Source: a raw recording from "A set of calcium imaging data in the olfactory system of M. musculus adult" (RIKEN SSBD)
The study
In vivo two-photon GCaMP imaging at several levels of the adult mouse olfactory system, comparing activity during nasal airflow and during odors at several dilutions. This is one recording of many and was not chosen for what it shows; it may be uneventful.

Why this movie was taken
It is an odor trial, amyl acetate 1:2000 (read from the file label), filmed in olfactory bulb glomeruli; the signal is inferred to come from mitral/tufted cell dendrites. GCaMP (variant not recorded) brightens when calcium rises. Artificial sniffing, one cycle per 0.6 s, is inferred. Both panels show the same 473 x 24 µm strip. Top: gray fluorescence. Bottom: dF/F against the mean of 36-41 s, blurred by 4 µm: black no change, red +30%, yellow +80%, white +150% or more, blue -25%, cyan -50%. Detector offset was not subtracted. There are 257 frames, 0.109 s apart, each the mean of 3 scans, covering 36.0-63.8 s of a 70 s recording. Odor onset is not recorded; about 43 s is inferred from other sampled trials of the series, and the end is unknown. There is no motion or bleaching correction, so shifts or slow drift can look like dF/F changes.

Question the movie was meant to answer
Does fluorescence along the strip change around the inferred odor time, where, in which direction and for how long, and does it vary with the sniff cycle?

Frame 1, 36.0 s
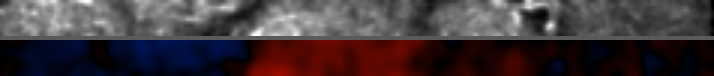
The strip crosses several olfactory bulb glomeruli, rounded neuropils where axons of sensory neurons sharing one odorant receptor synapse onto the apical tufts of mitral and tufted cells. GCaMP here probably reports calcium in those tufts, raised by sensory glutamate and the cells' own spiking, and restrained by periglomerular and granule cell inhibition. In other work, nasal sensory neurons respond to airflow pressure as well as odor, so each artificial sniff can drive some glomeruli rhythmically with no odor present. Amyl acetate should then add excitation in glomeruli whose receptors bind it, and may suppress others or shift their timing within the sniff.

About 7 s before the inferred odor onset, the glomeruli are already in different states. A mid-strip territory roughly 120 µm wide, one large glomerulus or two adjoining ones, sits modestly above its 36-41 s mean, while its neighbor across the dim gap is slightly below. The change stops sharply at that gap, as expected if each glomerulus is a separate functional unit, and is hard to explain by tissue shift alone. Farther along, tufts lie near their mean around a dark hole, probably a capillary. The contrast may reflect sniff phase or spontaneous activity; one frame cannot tell.

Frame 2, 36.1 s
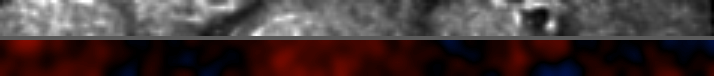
The glomeruli on the far side of the dim gap gain calcium signal while the mid-strip territory begins to lose it, so the contrast at 36.0 s was a passing state, not a lasting difference between units. Within about 0.1 s the end glomerulus goes from slightly below its mean to modestly above it. Its neighbor beside the gap returns to near baseline, and the mid-strip tufts stay raised but weaken, mostly in the half away from the gap.

Opposite changes in neighboring glomeruli would fit tufts driven at different phases of the sniff, set by when sensory input arrives and how local inhibition shapes it. That remains a guess: the changes are small, and two frames sample only a sixth of the inferred 0.6 s cycle. Adjoining gains and losses around the probable capillary more likely reflect slight tissue movement or blood flow than dendritic calcium. Odor is not expected yet.

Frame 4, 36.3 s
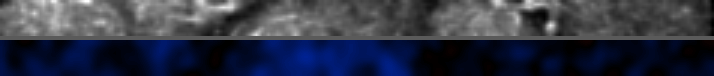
The mitral and tufted tufts on both sides of the dim gap fall into a low-calcium phase, with mid-strip leading. Mid-strip tufts drop from clearly raised to near their mean in about 0.1 s, while the end glomerulus stays raised; 0.1 s later both are below the mean, mid-strip most. The earlier opposite changes therefore look more like one rise and fall, delayed by roughly 0.1 s in the end glomerulus.

Probably sensory drive is waning between sniffs, so the tufts fire less and clear calcium, perhaps helped by periglomerular inhibition. Dipping below a mean that averages over sniffs marks a trough, not necessarily active suppression. The glomerulus beside the probable capillary and the tissue beyond it barely change, and the mid-strip fall stops at their dim border, suggesting weaker airflow drive there. That argues against whole-field dimming, though local focus shift remains possible; a return at about 0.6 s intervals would support sniff coupling.

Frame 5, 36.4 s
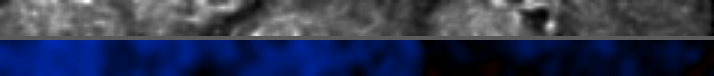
The end glomerulus now reaches its own low-calcium phase, about 0.1 s after mid-strip. Its mitral and tufted tufts, only slightly below their mean at 36.3 s, drop together to about 13% below it, the deepest level on the strip. The neighbor beside the gap falls with them, from about 4 to 9% below its mean, so both glomeruli on that side of the gap share the later timing. The mid-strip tufts stay low but have stopped falling and may be starting to recover.

The end glomerulus thus trails mid-strip in the trough much as it did near the high phase, strengthening the case for one shared rhythm with a delay that differs between glomeruli. High to low takes roughly 0.3 s in each, compatible with half of a 0.6 s sniff, though a full cycle has yet to be seen. The lag may come from later sensory input, slower calcium decay or local inhibition. Tissue beyond the mid-strip border still stays near its mean, so whole-field dimming remains unlikely.

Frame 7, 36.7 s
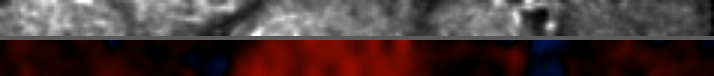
The mid-strip mitral and tufted tufts enter a new high-calcium phase, about 0.65 s after they were raised at 36.0 s. This first return close to the inferred 0.6 s sniff supports airflow-driven input, though one repeat does not establish a rhythm.

Mid-strip tufts climb from clearly below their mean to above it in about 0.1 s, then rise further. The half away from the gap leads, as it did in the earlier fall, hinting at two adjoining glomeruli or uneven input within one. The end glomerulus is still low during that first step and only then rises just past its mean, again trailing by about 0.1 s. Fresh sensory glutamate release probably drives the rise, with input timing or local inhibition setting the lag.

Tissue beyond the mid-strip border also rises slightly, so it may be weakly driven rather than silent. The dip beside the probable capillary more likely reflects blood flow or movement.

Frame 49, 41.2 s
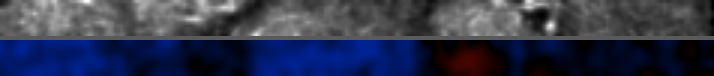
The glomeruli are still cycling through the same airflow-linked rhythm 4.5 s later, so the present low state of the mid-strip and end tufts is a trough, not lasting suppression. Mid-strip mitral and tufted tufts went from one trough to the next in about 0.6 s, which makes sniff coupling more convincing. Their calcium rose within about 0.2 s and fell over about 0.3 s, probably because a brief burst of sensory input is followed by slower calcium clearance and indicator decay.

The end glomerulus still peaks and sinks about 0.1 s after mid-strip, so its delay has held throughout this baseline, set perhaps by receptor neuron timing or local inhibition. Swings remain modest and similar to before, with no sustained change, as expected before odor.

Tufts beside the probable capillary are slightly raised while mid-strip is low, but they only wander slowly by a few percent and show no sniff rhythm. Airflow probably drives this glomerulus little or not at all, in contrast to the tissue beyond the capillary, which pulses weakly.

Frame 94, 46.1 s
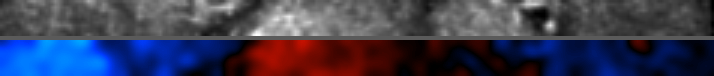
The glomeruli have split into different lasting states since about 43.1 s, consistent with odor arriving then. Mitral and tufted tufts in the end glomerulus failed to make their next pulse, were about 30% below their mean by 43.7 s, and now move between 23 and 34% below it: sustained suppression, not the airflow trough. Mid-strip responded in two steps, first a weakened pulse and a deeper trough near 43.6 s, then excitation peaking 15-23% above its mean at 44.4-44.9 s. That rise is already fading; peaks near the gap still reach 16%, but the half away from it is nearly back to its mean. The neighbor beside the gap (about 7%) and the tissue beyond the capillary (about 5%) are held slightly low from the same moment, so suppression is widespread but graded. The abrupt, unit-specific changes and almost unmoved tissue argue against shift or bleaching.

The end glomerulus still pulses at its pre-odor time in the sniff, at about half size. Mid-strip now peaks some 0.1 s earlier than before, stretching the lag past 0.2 s, so the end glomerulus is lowest near the mid-strip peak. Odor plus airflow may bring mid-strip sensory neurons to threshold sooner, or inhibition may cut their pulse short. Steady local inhibition, or odor silencing its sensory neurons, could hold the end glomerulus down.

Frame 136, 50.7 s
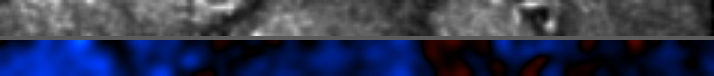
The odor-linked response has weakened but not ended, and suppression now outlasts the mid-strip excitation. Mid-strip tufts have lost their sustained rise: they only briefly exceed their pre-odor mean near the gap and sink about 10-12% below it between sniffs. Their end away from the gap reaches its mean at best, supporting two adjoining glomeruli or uneven input within one.

The end glomerulus still stays below its mean, from about 27% low when mid-strip peaks to 12-14% low as mid-strip ebbs, and the two are now almost fully in antiphase. Mid-strip is the one that moved: its pulse has crept to nearly 0.2 s earlier in the sniff than before odor, while the end glomerulus keeps its original timing and its pulses are regrowing. Its dips are therefore troughs of its old airflow rhythm on a lowered calcium level, rather than fresh suppression set off by each sniff. In other work, stronger odor drive makes mitral cells fire earlier, though by only tens of milliseconds [PMC6306510].

Sensory neuron adaptation could explain the fading excitation, and persistent inhibition or silenced sensory input the remaining suppression; odor withdrawal with a lingering aftereffect is also possible. The neighbor stays about 7% low, and tissue beyond the capillary has recovered to 2-4% below its mean.

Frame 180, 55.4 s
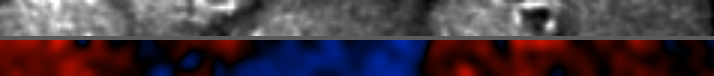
The end glomerulus breaks out of its sustained suppression: its mitral and tufted tufts rise above their pre-odor mean late in this sniff, which they had not done since about 43 s. They first sink as before, to about 23% below the mean as mid-strip climbs, then swing to about 13% above it within 0.3 s while mid-strip ebbs. One sniff earlier, at matching phase, they were still about 10% low, so the shift is abrupt, although the suppression had been easing slowly since 50.7 s.

Release from periglomerular inhibition, perhaps with rebound firing or returning sensory input, could explain this. Odor ending around 55.1 s is a plausible trigger, making withdrawal before 50.7 s less likely. In a companion trial of the same strip, the response to increased airflow breaks off at about the same time, which supports a common end to the stimulus period.

Mid-strip tufts also respond: their pulse at 55.1 s is the largest for several seconds, reaching 10% above the mean near the gap, before they sink again. The neighbor regains its mean, and the capillary-side glomerulus and the tissue beyond rise about 8%; because mid-strip falls meanwhile, uniform brightening is unlikely, though local focus shift may contribute.

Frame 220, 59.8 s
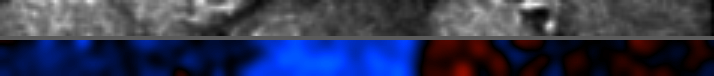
The end glomerulus has rebounded and settled, while the mid-strip tufts have moved into sustained low calcium. Mitral and tufted tufts in the end glomerulus overshot first: their sniff peaks reached 21-23% above the pre-odor mean at about 56.0-56.5 s, with even the troughs near or above it, then declined. They now swing from about 8% below to 10% above, close to the pre-odor range. Mid-strip pulses have moved back to their original place in the sniff, so the end glomerulus again trails them by about 0.1 s. This strengthens the case that odor has ended.

Mid-strip tufts slid down as the end glomerulus rebounded, from about 55.8 to 56.7 s, and have stayed below their pre-odor mean all through the sniff, now about 12-15% low at their peak and 25% in the trough. They still pulse with airflow, at about half the pre-odor size, so input persists on a lowered calcium level. Having been the excited unit, they may show post-odor inhibition, afterhyperpolarization or adapted sensory terminals. In the companion airflow trial, the end glomerulus and, less strongly, mid-strip also dip after the stimulus, so such an aftereffect does not require odor. The sharp borders, with the capillary-side glomerulus slightly raised, argue against uniform bleaching, though local focus drift could contribute.

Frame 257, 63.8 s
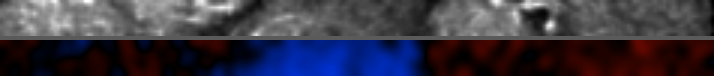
The mid-strip tufts are recovering from their post-odor low while continuing to follow the sniff. Four seconds ago their mitral and tufted tufts peaked about 12-15% below the pre-odor mean; now they nearly regain it and fall about 20% below it in the trough. The swing is roughly 20%, larger than after odor offset and approaching its pre-odor size, so airflow input persists while the underlying calcium level climbs back. Fading inhibition or afterhyperpolarization, or recovery of adapted sensory terminals, could all explain this. The partial return argues against progressive bleaching, though slow focus drift remains possible.

The end glomerulus keeps its pre-odor rhythm, with its trough and peak each about 0.1 s after mid-strip, but its level has sunk past the baseline as the rebound faded: it now swings from about 15% below to 4% above its mean. Late undershoot or slow drift could explain this. Tissue beyond the capillary rises about 6% around and after the mid-strip peak and returns to its mean in the trough, which strengthens the earlier suggestion of weak airflow drive there. By the last frame mid-strip is sinking again, its recovery incomplete.

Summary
Each glomerulus joins one class of sensory axon to mitral and tufted dendrites, while local interneurons restrain the output. Before odor (36-43 s), tufts pulsed modestly about every 0.6 s, probably from airflow-driven sensory input, which in other work reaches about half of glomeruli [PMC13116878]. The end glomerulus and its neighbor trailed mid-strip by about 0.1 s.

At about 43.1 s the end glomerulus dropped abruptly. Its tufts stayed suppressed until about 55.2 s, most deeply over the first several seconds. Mid-strip first dipped, then was excited to about 20% above its mean at 44.4-44.9 s; this faded by about 48 s and the level went on sinking. Meanwhile mid-strip pulses crept up to 0.18 s earlier in the sniff, while the end glomerulus kept its timing, so the two came into antiphase. Just after 55.2 s the end glomerulus rebounded above its pre-odor mean, strongest near 56-57 s and fading over several seconds. Mid-strip instead fell into a sustained low, its timing back to normal by 59.8 s and its level partly recovered by 63.8 s. Odor probably lasted about 12 s, combining suppression of airflow-driven units with brief excitation and retiming of mid-strip.

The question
The movie answers this largely. The end glomerulus is suppressed from about 43.1 to 55.2 s, moving between 23 and 34% down near 46 s and 9 to 28% down near 54.5 s. Mid-strip rises briefly, loses that rise, and is about 22% low at 57-59 s. The neighbor (about 7%) and tissue beyond the capillary (about 5%, easing) are held down over the same window; the capillary-side glomerulus shows no sustained odor change and no pre-odor sniff rhythm. The sniff rhythm persists elsewhere, and its timing changes in mid-strip, not in the end glomerulus. Abrupt switching and movement under half a micrometer oppose bleaching or simple shift, though focus changes remain possible. In the companion trial of the same strip, increased airflow raises the end glomerulus, its neighbor and the far tissue over nearly the same window without retiming mid-strip. Odor timing is unrecorded and this is one odor trial, so causation and odor specificity remain unsettled; unsubtracted offset leaves true amplitudes uncertain.

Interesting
1. *Mid-strip fires earlier in the sniff while the end glomerulus keeps time.* The mid-strip pulse advances by about 0.13 s at 46 s and 0.18 s by 54 s, then returns. Odor may add to airflow so that sensory neurons reach threshold sooner, though advances reported with stronger odor are only tens of milliseconds [PMC6306510]; inhibition cutting the pulse short is an alternative. The shift is clear, its cause is not. Image sensory terminals alongside tufts, record the airflow, and block periglomerular or short-axon-cell output.

2. *Suppression ends in a rebound.* Sniff peaks after 55.2 s exceed pre-odor peaks across the whole end glomerulus, then decline. Release from inhibition, rebound firing or recovered sensory input could explain it; odor can inhibit sensory inputs themselves [PMC7335155]. Vary odor duration, repeat trials with motion correction, and record mitral cell voltage.

3. *The excited unit later goes low while still pulsing.* Mid-strip swings around a lowered level after 56 s, suggesting that tonic calcium and sniff-locked input are partly separate. A similar dip in the end glomerulus follows increased airflow, so odor is not required for such an aftereffect. I am moderately sure, since focus drift could contribute. Compare dilutions with a calcium-insensitive reference dye, and image sensory terminals for adaptation.

